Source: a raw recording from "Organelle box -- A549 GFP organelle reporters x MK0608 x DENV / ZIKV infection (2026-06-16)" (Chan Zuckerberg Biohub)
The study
Live human lung adenocarcinoma A549 cells carry one GFP organelle marker and one mCherry virus reporter. Wells are uninfected or infected with the virus matching the reporter, and receive MK-0608, an inhibitor of viral genome replication, or its solvent DMSO.

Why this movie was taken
It is one of 16 fields of well D1 (dengue virus plus 30 uM MK-0608), in a set with uninfected and DMSO wells for comparison. Top left: GFP-SEC61B, an endoplasmic reticulum marker (maximum projection, possibly not the whole cell depth). Top right: label-free phase, one plane. Bottom left: mCherry pAL40, a dengue infection sensor; from general knowledge, such sensors are anchored in the endoplasmic reticulum and move to the nucleus once cut by the viral protease. Bottom right: merge, GFP green, mCherry magenta. Spinning-disk confocal, 0.353 µm per pixel. Four frames, at 0, 6, 12 and 18 h after the first; filming began a few hours after virus was added, dose not given. Cells can move, divide or detach unseen between frames. Contrast is fixed, gamma 0.7; bright parts can saturate. Bleaching, drift and focus are uncorrected. Fields of one well may overlap and are not independent replicates.

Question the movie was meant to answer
In cells given dengue virus and MK-0608, what do the sensor, the endoplasmic reticulum marker and the cells do over 18 h?

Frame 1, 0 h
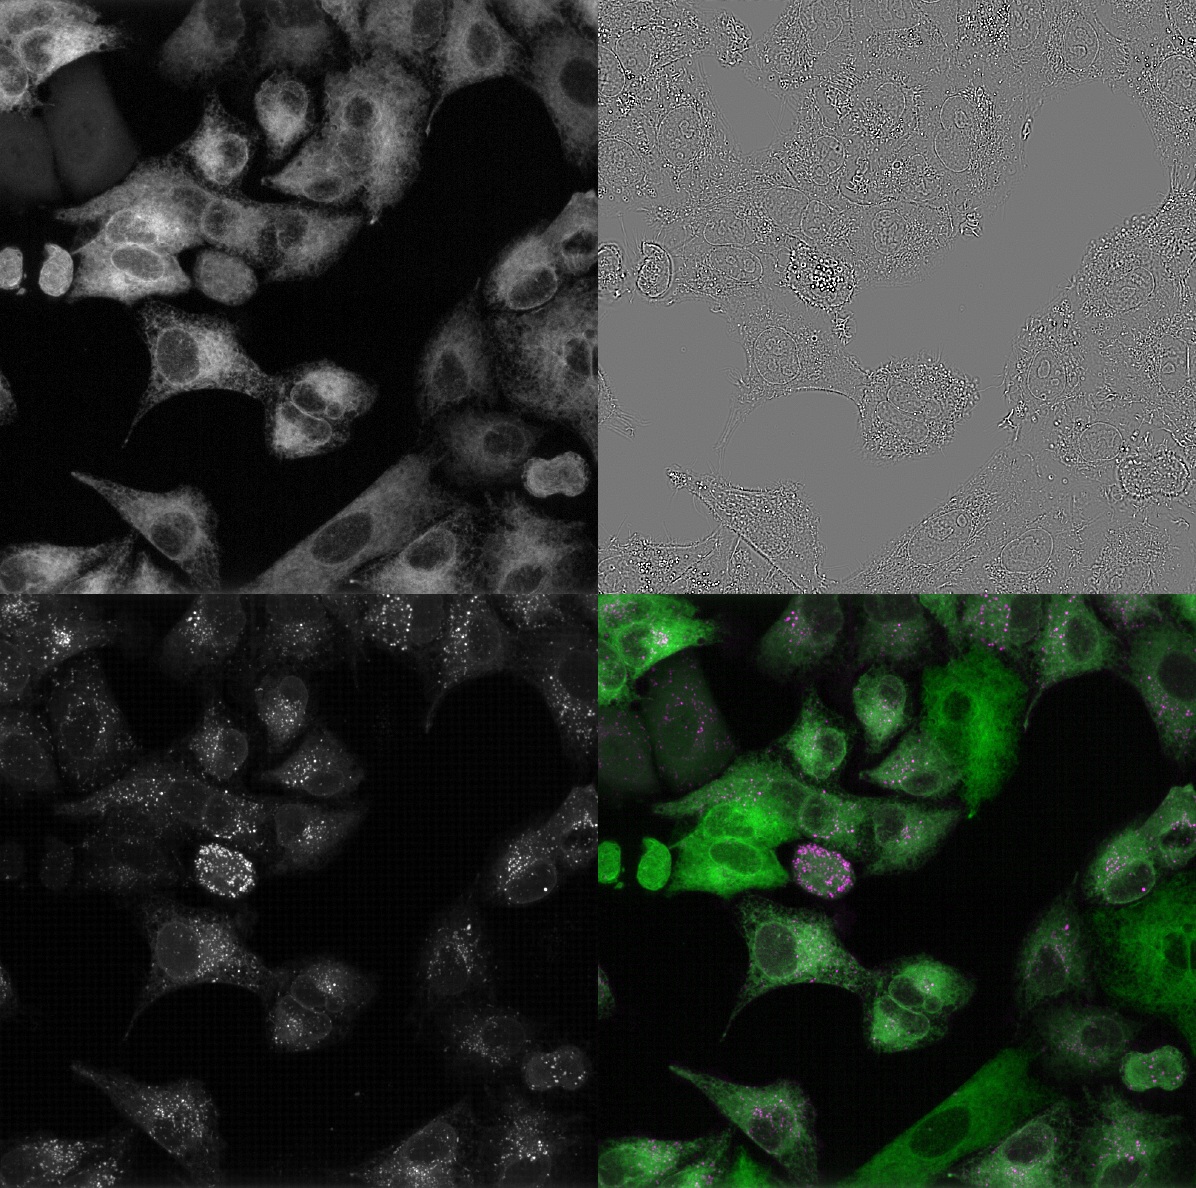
These A549 cells are set up to show whether dengue virus becomes active at the endoplasmic reticulum (ER). The incoming RNA genome is translated on ER membranes, where the viral NS2B-NS3 protease helps cut the polyprotein; the polymerase then copies the genome in remodelled ER. MK-0608, a nucleoside analogue, should block that copying but not translation of the incoming genomes, so little protease should build up. A cut sensor would send mCherry into the nucleus.

At this early stage the ER looks ordinary: SEC61B outlines nuclear envelopes and spreads through a fine peripheral network, dense beside the nucleus, with no obvious large perinuclear clumps. Expression varies, and two neighbouring cells carry only a faint, diffuse signal. The sensor gives a weak cytoplasmic haze plus bright puncta, and no nucleus stands out strongly, so there is no clear sign of cleavage. The puncta are probably mCherry accumulating in lysosomes, though no marker here tests that. Several SEC61B-bright cells have almost no sensor and could not report infection.

Most cells are spread and attached. A few are compact: a paired or constricted one may be dividing, while a rounded, puncta-filled one could be mitotic or dying. Dark nuclei cannot yet distinguish drug protection from early or absent infection.

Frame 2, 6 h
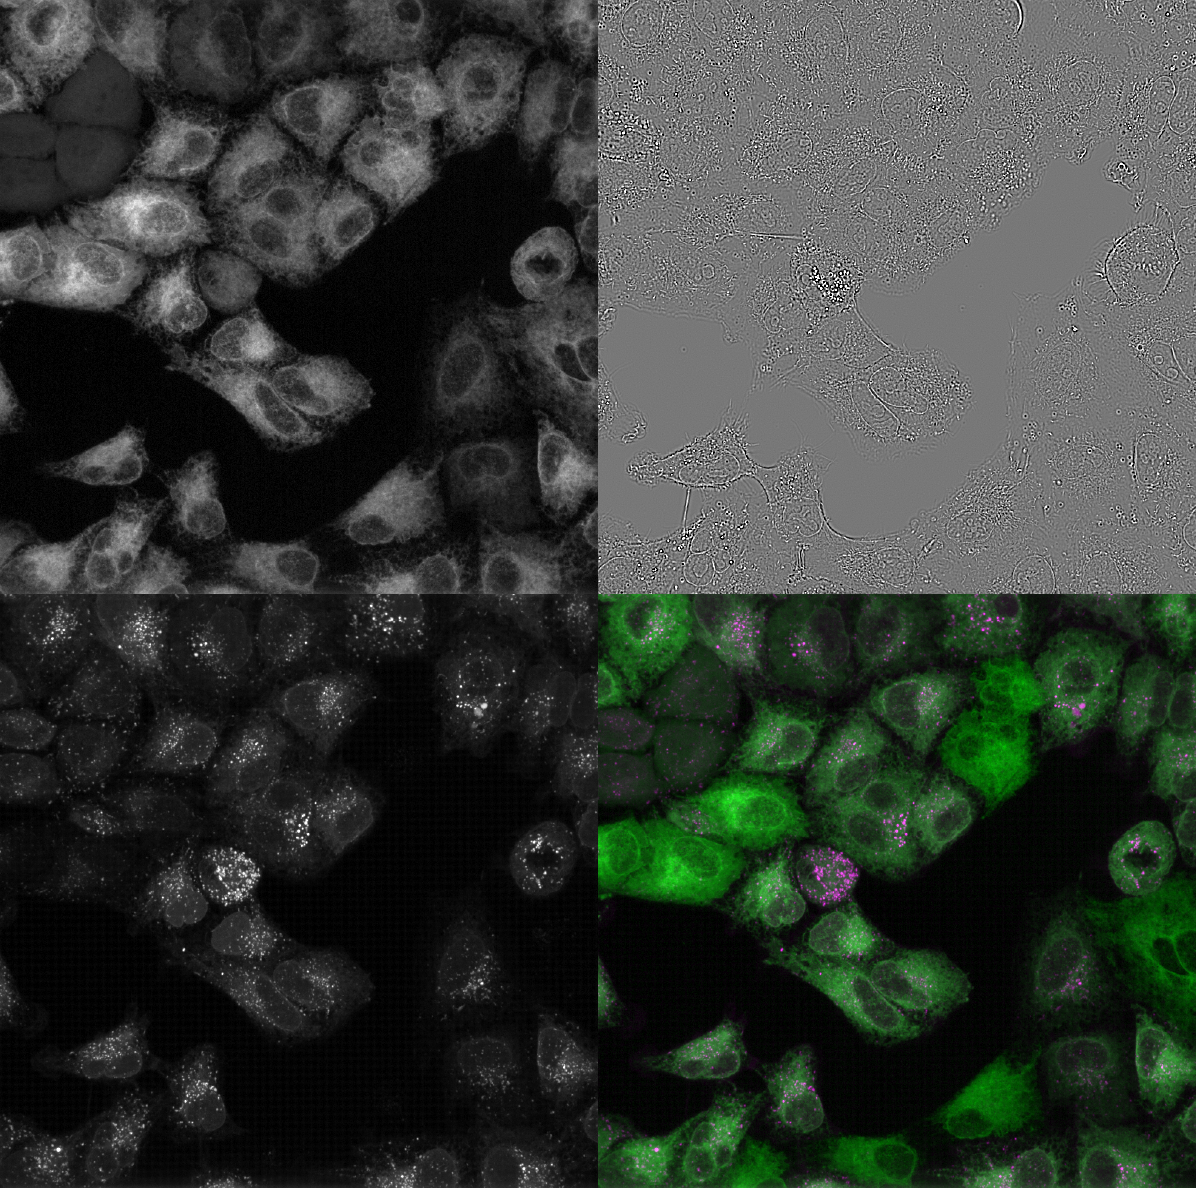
The cells are still growing and dividing, with no clear sign that dengue protease has accumulated. The two neighbours with faint SEC61B are now a group of four, best explained by both dividing. The constricted cell of 0 h has gone and a spread cell lies beside its place, as expected if it was finishing division; the two compact, sensor-poor cells have likewise been replaced by spread ones. At the edge of the gap another cell is in mitosis: it has rounded up, and its ER surrounds a dark centre, probably the chromosomes and spindle, with sensor puncta gathered around it.

The sensor stays as puncta and weak cytoplasmic haze. A few nuclei show faint mCherry, but similar ones were present at 0 h, so this is not convincing cleavage. SEC61B still outlines nuclear envelopes, some notched or paired as at 0 h, and a peripheral network, without obvious infection-like remodelling.

The rounded, puncta-filled cell is still round, making ordinary mitosis unlikely; it may be stressed or dying, from an unknown cause. This quiet fits replication blocked by MK-0608, but also slow or absent infection.

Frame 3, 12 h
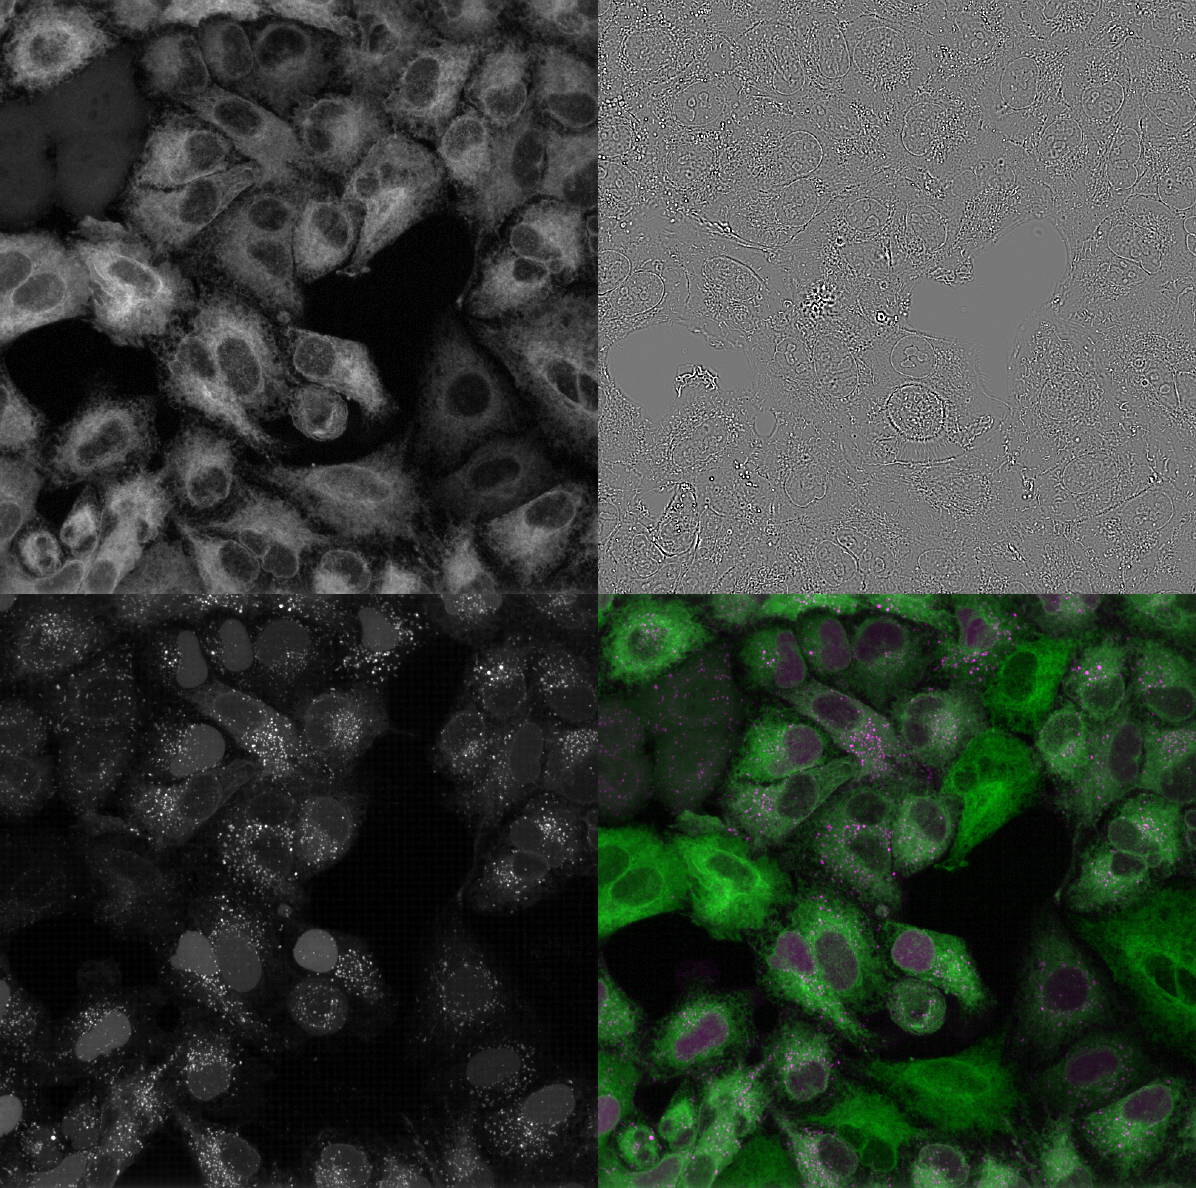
Dengue protease has probably become active in many of these cells: about a dozen nuclei now fill with mCherry, clearly above the brightest nuclear haze at 6 h, and a few more are weakly raised, as expected if the sensor has been cut from the ER. Uninfected fields, with or without the drug, show no such filling at this time, so infection is the best explanation. MK-0608 has therefore not kept the sensor silent. Either some genome copying escapes the drug, or protease translated from incoming genomes slowly cuts enough sensor; the frames cannot separate these.

Neighbours with dark nuclei but visible sensor suggest uneven infection or timing. Sensor-positive cells still have a spread, reticular ER, no more gathered beside the nucleus than at 0 h, so cleavage precedes any obvious ER change.

Cells have narrowed the gap, and two adjacent cells where the mitotic cell stood are probably its daughters. Another cell, beside a strongly positive one, has rounded up with curved ER sheets at its rim and diffuse mCherry inside, most likely in mitosis. The puncta-filled round cell is no longer recognisable, but a cluster of refractile granules like its own remains near its place, so it may have died and left remains; spreading or engulfment by a neighbour is also possible.

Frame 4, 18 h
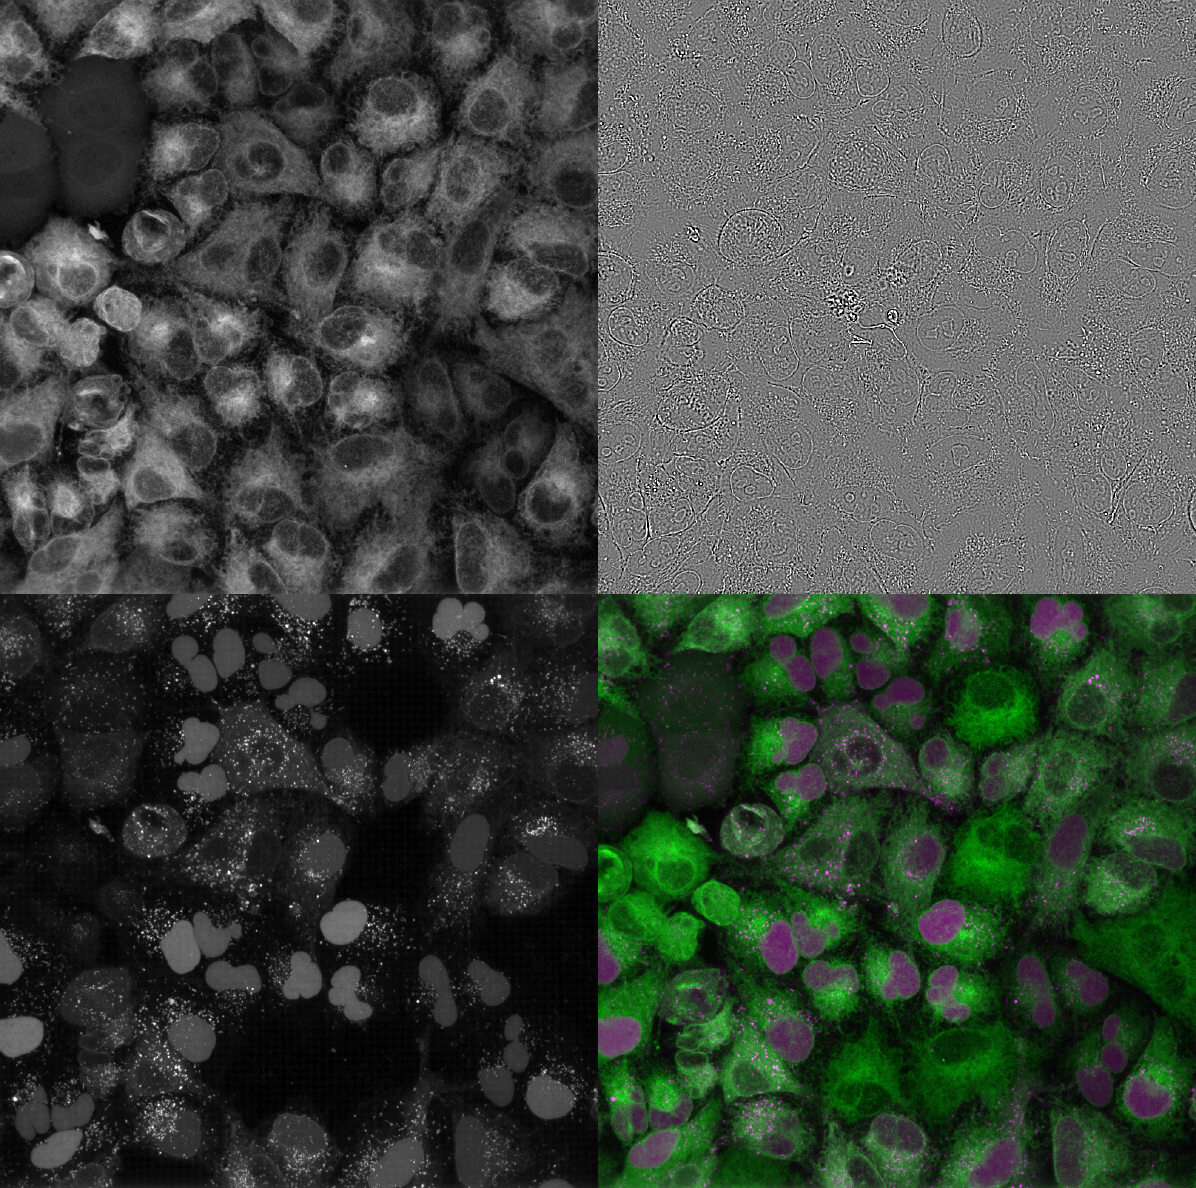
Dengue protease activity has spread through much of the layer, and some infected cells are now rebuilding their ER, despite MK-0608. Roughly three dozen nuclei contain clear mCherry, nearly three times as many as at 12 h, several strongly. In about a third of these cells, mainly the strongest, SEC61B gathers into a mass beside the nucleus denser than almost any uninfected cell shows; most weaker positives still look like uninfected cells. In other work, flavivirus nonstructural proteins gather ER into juxtanuclear compartments, even expressed without the polymerase [PMC10754076], so this is probably the same process. Many positive nuclei are kidney-shaped or lobed around the dense ER, but uninfected cells show this shape too, so it is not evidence of infection.

The remodelling suggests substantial viral protein, and so probably some genome copying that escapes the drug, though it does not measure copying. In a DMSO dengue field at the same time, such masses fill most cells and nuclei are brighter, consistent with a drug that weakens or delays infection. New positives could be late reporters or early spread.

Cells have closed most gaps by migration and growth. Several are rounded: some have sheet-like ER around a dark centre, suggesting mitosis; with no closed nucleus to hold it, cut sensor would disperse, so they cannot be called uninfected. A compact, sensor-poor pair may be newly divided daughters or dying cells.

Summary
Dengue translates its RNA genome and copies it on ER membranes, and its protease should cut the ER-anchored sensor and send mCherry into the nucleus. At 0 and 6 h, A549 cells kept a spread, reticular ER, with sensor as puncta and weak haze. They were already dividing: two cells with faint SEC61B became four, and another was in mitosis at 6 h. By 12 h about a dozen nuclei held clear mCherry, so protease had probably become active while the ER still looked ordinary. By 18 h roughly three dozen nuclei were positive. In about a third of these cells, mainly the strongest, SEC61B had massed beside the nucleus beyond the usual uninfected range, probably as viral proteins reorganised the membranes. The detectable order was sensor first, ER second, though six-hour gaps hide exact timing. Division and migration meanwhile closed most gaps. A few cells were rounded, several probably in mitosis; one puncta-filled round cell may have died, but the layer did not collapse.

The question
In cells given virus and drug, the sensor is quiet at 0 and 6 h, enters some nuclei by 12 h and many by 18 h; SEC61B condenses beside the nucleus in a minority of positive cells; most cells stay attached and the layer fills in. Two uninfected fields, one with the drug and one with DMSO, show no filled nuclei over 18 h, so dengue protease activity is the best explanation. In two DMSO dengue fields most nuclei are already positive at 12 h, with brighter nuclei and larger ER masses by 18 h. So 30 uM MK-0608 did not fully block infection here but probably delayed or weakened it. That is plausible: reported half-effective doses for several flaviviruses, including dengue, are 5 to 15 uM [PMC4862633], although cells and assays differ. Another drug field from this well had more positives, so fields vary; with one well per condition the size of the effect is not established. The sensor reports protease, not RNA copying, and sensor-poor cells cannot report.

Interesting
1. The ER mass follows sensor strength: about half of strongly positive cells have one at 18 h, but few weak ones. A viral-protein threshold, or simply longer infection, could explain this. Moderate confidence, from one field. Kidney-shaped and lobed nuclei are not specific, since uninfected A549 cells have them. Test: image the sensor, SEC61B and double-stranded RNA every 30 minutes, and score nuclear shape against uninfected cells.

2. Positive cells keep bright mCherry puncta while the haze between them is dimmer than in uninfected cells (18 h). Protease may empty the ER pool but miss mCherry held in lysosomes. Moderate confidence. Test: add a lysosome dye and compare with a cleavage-resistant sensor.

3. Infection may follow lineage. In the faint-SEC61B group, judged by position, both cells on the side of one original cell have nuclear mCherry at 18 h, one weakly, and both on the other side stay dark. Daughters may inherit infection; local spread, chance and crowding could also explain it. Low confidence. Test: track lineages at short intervals, with neutralising antibody added after entry.

